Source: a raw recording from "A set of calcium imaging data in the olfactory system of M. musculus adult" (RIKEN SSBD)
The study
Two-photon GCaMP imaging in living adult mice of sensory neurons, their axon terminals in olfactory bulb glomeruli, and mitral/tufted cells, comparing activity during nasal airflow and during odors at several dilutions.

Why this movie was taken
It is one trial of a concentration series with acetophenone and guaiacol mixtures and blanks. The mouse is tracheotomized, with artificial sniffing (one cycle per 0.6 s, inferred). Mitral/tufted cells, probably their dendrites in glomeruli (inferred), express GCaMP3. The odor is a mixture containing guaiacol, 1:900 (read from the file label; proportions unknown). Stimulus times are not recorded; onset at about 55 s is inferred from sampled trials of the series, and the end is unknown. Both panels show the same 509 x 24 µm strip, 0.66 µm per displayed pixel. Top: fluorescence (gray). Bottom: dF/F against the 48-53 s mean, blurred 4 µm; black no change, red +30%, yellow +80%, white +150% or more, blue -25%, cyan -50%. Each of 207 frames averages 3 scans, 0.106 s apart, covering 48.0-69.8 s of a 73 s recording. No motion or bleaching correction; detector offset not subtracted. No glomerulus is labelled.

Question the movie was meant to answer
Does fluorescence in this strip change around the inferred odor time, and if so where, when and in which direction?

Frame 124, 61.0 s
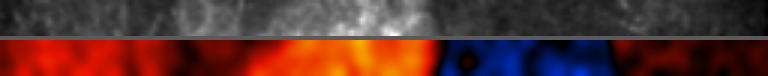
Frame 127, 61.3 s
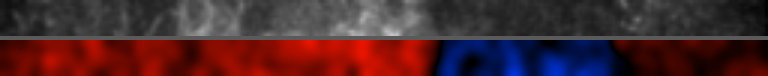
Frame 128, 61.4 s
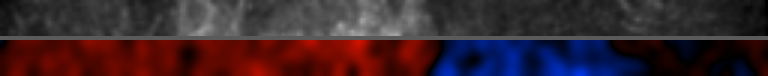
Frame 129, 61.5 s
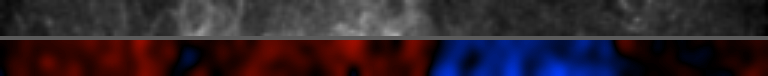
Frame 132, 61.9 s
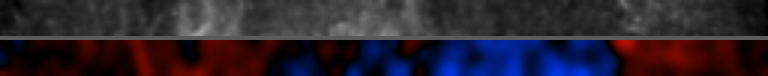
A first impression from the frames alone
The first responder sinks below baseline and loses its airflow rhythm while odor still drives its neighbour. Seen: dF/F here passes from over 100% up to about 8-13% low by 59.5-61 s, nearly flat within the initial response borders, while the middle group is still re-driven each sniff until about 61.1 s and the far right still cycles. Known: receptor adaptation, presynaptic inhibition and lateral inhibition can all lower glomerular output. Inference: this suppression is probably a loss of tonic airflow drive in a glomerulus desensitized by its own odor. 'Inhibited' output would then mean lost mechanosensory drive. The notes describe the event but cannot assign its origin.

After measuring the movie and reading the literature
Strongly driven glomerulus loses its sniff rhythm
A few seconds after a strong odor starts, one unit of a mouse's smell-processing brain area falls slightly below its resting glow and stops pulsing with each artificial sniff while its neighbours keep pulsing; temporary adaptation of its input is the leading explanation, but the cause was not tested.

What causes the event cannot be tested here: there is no sensory-terminal imaging, airflow-off trial or odor trace, and all movies come from one strip in one mouse.

The event itself is real. Before odor the first responder pulses at 0.6 s with about 13% amplitude. Odor drives it above 250%. At 59.2-61.2 s it is at -8% with a 3% rhythm, while the middle territory is near +100% with a 27% rhythm and the far right cycles at 12%. The deepest point, about -24% with a 1% rhythm, comes at 61.2-63.0 s, after all responding territories fall together. So the first reader's timing is only half right. Depth is uncertain because black level is unknown (-4% and -11% with offset included). Shift is at most one pixel, the borders match the odor response, and the territory recovers. Frame averaging keeps 95% of a 0.6 s rhythm.

The first responder loses its rhythm during odor in 3 of 4 odor trials, and in no blank (1 opened). Among territories with a measurable resting rhythm, flat runs beginning by 64 s occur in 8 of 10 glomerulus-trials with peaks of at least 100%, in 1 of 6 weaker ones, and in 0 of 4 in the blank. These are repeated looks at four territories. A far-right territory in the acetophenone 1:8100 trial shows a different suppression: immediate, without excitation, ending at offset.

The leading account, inferred at about even odds, is input-side adaptation: a heavily driven set of sensory neurons briefly stops relaying both odor and airflow. Several measurements go against a simple version. My test that dip depth follows resting rhythm failed once the nearly rhythm-free left territory was removed (rho -0.26); depth then follows response size (rho -0.59), which self-inhibition or a calcium undershoot would also give. Longer flat runs at higher dose appear in only 3 of 5 comparisons. One weakly driven territory (+24%) also went flat and low; one strongly driven territory never did, and another did so only late. The overshoot to +37% and a second late flattening in the acetophenone 1:8100 trial are unexplained. The claim that 'inhibition' here means lost airflow drive is therefore possible but unproven.

The kind of event is known. Glutamate imaging on mitral/tufted dendrites shows dose-dependent adaptation, lost inhalation coherence and below-baseline suppression matched to reduced input (PMC8059884), and airflow-driven resting activity is established (PMC13116878). What was not found in passages read is a glomerulus losing its odor-free sniff rhythm for seconds after odor while neighbours keep theirs. The probable source paper (Iwata et al. 2017) could not be opened; its Figure 6 or S6 may plot these recordings.

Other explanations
1. Postsynaptic, granule-cell or feed-forward inhibition (about 30%). For: can flatten output; weakly excited Acp 1:8100 middle was suppressed after offset; depth grows with response size, as self-inhibition predicts. Against: Gua 1:100 R1 stays flat to 69.8 s although the other imaged territories are near baseline. Unseen glomeruli or slow self-inhibition remain possible. Literature: suppressed mitral/tufted calcium usually comes with lower glutamate (PMC8059884), in other preparations.
2. Intrinsic after-hyperpolarization or calcium-extrusion undershoot after a large load (about 12%). For: depth follows response size without 'left' (rho -0.59). Against: flatness lasting 12 s in Gua 1:100, and rhythm lost in Acp 1:100 while still above baseline. Not excluded.
3. Odor-locked lateral or receptor inhibition without prior excitation (about 5% for R1). A visible case: far right in Acp 1:8100, -19% from onset, rhythm roughly halved, recovering at offset. R1 differs by being excited first and, in the main and Gua 1:100 trials, by outlasting the odor.
4. Motion, focus, bleaching, saturation or averaging (about 3%). Against: shift at most 1 px, glomerulus-shaped borders, recovery, rhythmic neighbours, unchanged blank, 95% rhythm transfer.

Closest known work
Nearest opened: PMC8059884 (passages read), glutamate onto mouse mitral/tufted dendrites. Same: adaptation with dose, inhalation coherence falling as concentration rises (0.86 to 0.56), biphasic excitation-then-suppression in 3.5% of pairs, suppressed calcium with glutamate below baseline, attributed to OSN adaptation, receptor inhibition or lost external tufted drive. Left as new: a territory losing its odor-free sniff rhythm for about 2 s or more after odor, while neighbours keep theirs; not found in the passages read.
Lecoq et al. 2009, 'Peripheral adaptation codes for high odor concentration in glomeruli' (PMC6666444; tried, not open): probably the nearest mechanism by title and citation; details not checked.
PMC13116878 (passages read): resting glomerular calcium is partly airflow-driven and allows 'graded decreases'; no transient after-odor rhythm loss in those passages.
PMC7378796 (passages read): odor-free sniff locking; no post-odor loss in those passages.
PMC6597857 (passages read): inhalation-linked suppression; detection depends on baseline activity.
PMC4672005 (passages read): adaptation resembles lower concentration; spiking, awake.
PMC5890244 (passages read): diverse excitation and inhibition among sister cells.
PMC7335155 (passages read): antagonism and inhibitory responses in OSNs.

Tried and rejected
- Needed but impossible here: sensory-terminal imaging, airflow off, odor timing, repeats in other mice.
- Dip depth follows resting rhythm more than response size: rho -0.49 against -0.31 over all 20 (minimum after 56.5 s); with the minimum taken after 61 s, -0.44 against -0.41; without 'left', -0.26 against -0.59. Withdrawn.
- General dose dependence: 3 of 5 only. Withdrawn beyond R1.
- Within R1 the dip does not follow the response map (r 0.03), although across territories depth does follow response size.
- Display artefact: gray and colour panels agree in sign and timing; black level changes depth only.
- First motion script failed; redone.
- Loss of sniffing or a period shift: rejected.
- Trial drift: blank R1 keeps 13-17% rhythm. Blank display scaling differs (F0 about twice), so only ratios were compared.
- Deepest dip during neighbour's odor drive: rejected.

